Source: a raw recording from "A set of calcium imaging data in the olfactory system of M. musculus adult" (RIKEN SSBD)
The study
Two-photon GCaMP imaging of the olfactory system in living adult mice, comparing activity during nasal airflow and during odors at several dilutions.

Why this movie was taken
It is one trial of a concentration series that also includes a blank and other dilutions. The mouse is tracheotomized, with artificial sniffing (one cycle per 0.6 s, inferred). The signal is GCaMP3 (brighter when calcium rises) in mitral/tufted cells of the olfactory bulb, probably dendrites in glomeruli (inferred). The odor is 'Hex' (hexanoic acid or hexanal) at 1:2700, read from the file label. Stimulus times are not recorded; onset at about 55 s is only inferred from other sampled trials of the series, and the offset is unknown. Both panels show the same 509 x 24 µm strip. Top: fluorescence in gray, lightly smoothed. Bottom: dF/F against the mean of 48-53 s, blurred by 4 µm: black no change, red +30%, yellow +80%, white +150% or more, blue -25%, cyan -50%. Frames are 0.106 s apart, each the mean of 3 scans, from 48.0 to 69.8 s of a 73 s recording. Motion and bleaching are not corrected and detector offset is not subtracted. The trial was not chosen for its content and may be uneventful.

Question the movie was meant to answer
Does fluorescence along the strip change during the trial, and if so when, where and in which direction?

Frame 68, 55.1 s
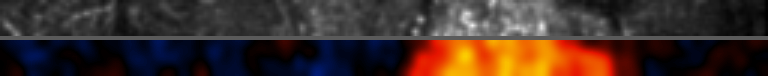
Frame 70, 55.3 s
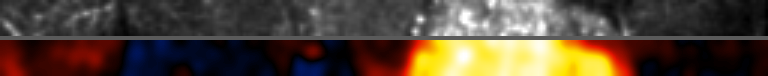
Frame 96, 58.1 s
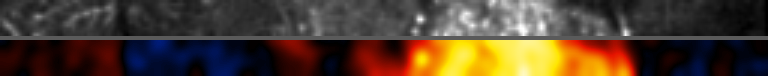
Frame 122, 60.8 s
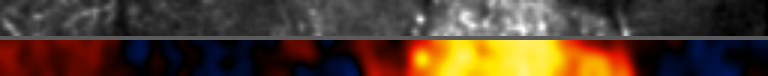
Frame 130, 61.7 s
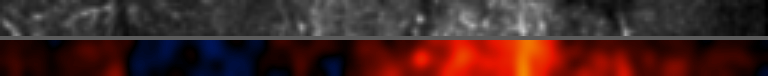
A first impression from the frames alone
One process is slow to fill as well as slow to empty. Seen: at 55.1-55.3 s the place where this process lies is a relative low within the responding core. By 56.0-56.7 s it has become the brightest stripe, and at 61.9-62.4 s it is the only strong excess left, fading by about 63.3 s. The notes describe only the slow decay; the late build-up is additional. Inference: slowness in both directions suggests a property of the compartment, such as a thicker trunk with low surface-to-volume ratio or strong buffering, or a cell integrating over several sniffs. It is less like a brief after-discharge. The notes find the slow decay at the same place at 1:8100 and 1:900.

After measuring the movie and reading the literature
One process builds late and outlasts its surroundings
In one mouse's olfactory bulb, a thin structure inside an odor-responding patch responds relatively weakly at the first sniff and stays lit about a second after the patch goes dark, in four of four odor trials; its late glow fits prolonged activity better than slowly draining calcium, but the cause was not tested.

What could not be tested comes first: the identity of this structure, whether it spikes, and what drives it. There is no z-stack, sparse label or stimulus record, and the sample is one process in one mouse, one trial at each of four dilutions.

Within the responding patch nearly every column of neuropil switches on and off together. One stripe, 3-5 µm wide, does not. In 4 of 4 odor trials it is relatively weak on the first sniff (0.69-0.78 of its later strength relative to its flanks; 106 other columns 0.87-1.16), and in 4 of 4 it keeps 0.33-0.43 of its response at 62-62.5 s, when other columns show -0.08 to +0.09. It becomes the brightest stripe in 3 of 4; an absolute early low is clear in 3 of 4. The blank shows no such event.

Display processing is an unlikely source. Each frame averages three scans, which blurs timing by about 0.1 s, against a late signal lasting about 1 s. Gray smoothing can mix the stripe with its neighbours, which would hide rather than make the difference. Clipping affects up to 36% of its pixels, but unclipped pixels agree. No shift or focus step was found.

The first reader favoured a slow compartment. In 3 of 4 trials the raw signal falls, pauses at 61.75-62.2 s, then falls faster; the fourth is unresolved. A drive that ends later, at 62.4-62.6 s, fits better than four kinds of passive model in 4 of 4, with BIC margins of about 45, 13, 48 and 28, the smallest in the main movie. No control column of 55 gives a comparable late drive. In 4 of 4 the gain over a leaky model exceeds all 20 simulations of a passive compartment.

Evidence the other way: 5 of 55 control columns also prefer an on/off model, with other timing; tail-only fits are slower than neuropil, 0.6-0.9 against 0.4 s; and a passive integrator describes the onset adequately. Some slow clearance may coexist. The fitted start is 55.1 s in three trials and 55.3 s in one, so weak recruitment is shown, not a delayed start. Whether the late signal is persistence or rebound depends on how much surrounding light is subtracted.

The reader's alternative, a cell integrating over sniffs, remains open. Facilitating and prolonged glutamate signals onto mitral/tufted dendrites are known (PMC8059884), as is timing diversity among sister cells (PMC6597857). What is left as new is both features in one process against adjacent neuropil, with similar timing at four dilutions. The source paper was unavailable, so it may already show this.

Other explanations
1. Passive slow compartment (thick trunk, buffering), the reader's lead; about 15% as sole cause. For: a leaky integrator (tau 0.5-0.75 s) gives slow rise, slow fall and lower modulation, and describes the onset adequately; tails of 0.6-0.9 s. Against: worse in 4 of 4 trials and misses the signal at 62 s. Slow clearance added to extra drive is not excluded.

2. Large calcium load with sensor saturation; about 10%. For: would hold, then drop. Against: Hill version worse in 4 of 4, leaving +0.04 to +0.06. Only simple Hill curves were tried.

3. Discrete OFF or rebound event rather than persistence; about 10%. For: process minus flank rises from 61.25 to 62.2 s and then falls in 4 of 4. Against: much of that rise is the flank falling; with subtraction factors of 0.5 or less the excess only persists.

4. Clipping, motion, focus, averaging; <3%. Unclipped pixels agree, no shift, controls in the same frames do not show it.

5. A dendrite of another glomerulus, or another cell type: untestable here.

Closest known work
Nearest: PMC8059884 (opened, passages read). Glutamate onto M/T dendrites shows slow 'facilitating' rises (example hexanoic acid) and prolonged increases returning slowly after odor offset. Same: both features. Differs: pooled glomerular glutamate, and different response types, not both in one process against its neuropil.

PMC6597857 (opened, passages): latency and duration diversity among sister tufted cells with artificial inhalation. Differs: cell bodies, single slow inhalations.

PMC3578271 (opened, passages): juxtaglomerular cells responding at odor offset. Differs: somata, transient OFF cells.

PMC5890244 (opened, passages): sister M/T cells differ in timing; electrodes, first sniff only.

PMC3610170 (opened, passages): sniff-locked M/T imaging; warns that offset signals can reflect sniff changes.

Left as new: weak first-sniff recruitment and about 1 s persistence together in one process, measured against adjacent neuropil, at 4 dilutions.

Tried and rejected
Half-cycle lag of the subtracted trace (208-285 ms): rejected; over-subtraction creates antiphase, and the raw process lag is only -12 to +14 ms. 'Skips the first sniff': rejected; the subtraction factor was set from that sniff, and independent fits start at 55.1-55.3 s. 'Faster second fall in every trial': narrowed to 3 of 4. 'Becomes the brightest stripe in every trial': narrowed to 3 of 4. A fixed delay: rejected; passive delayed fits gave 0.3-0.8 s and 0-0.8 s with a corrected drive. 'Nearly two sniff cycles': narrowed to about 1.5, from half-decay to fitted drive end. First registration failed, rerun. Neuropil tau at 1:100 not used (residual sniff rhythm). Blank: process column lag within 20 ms of neuropil.

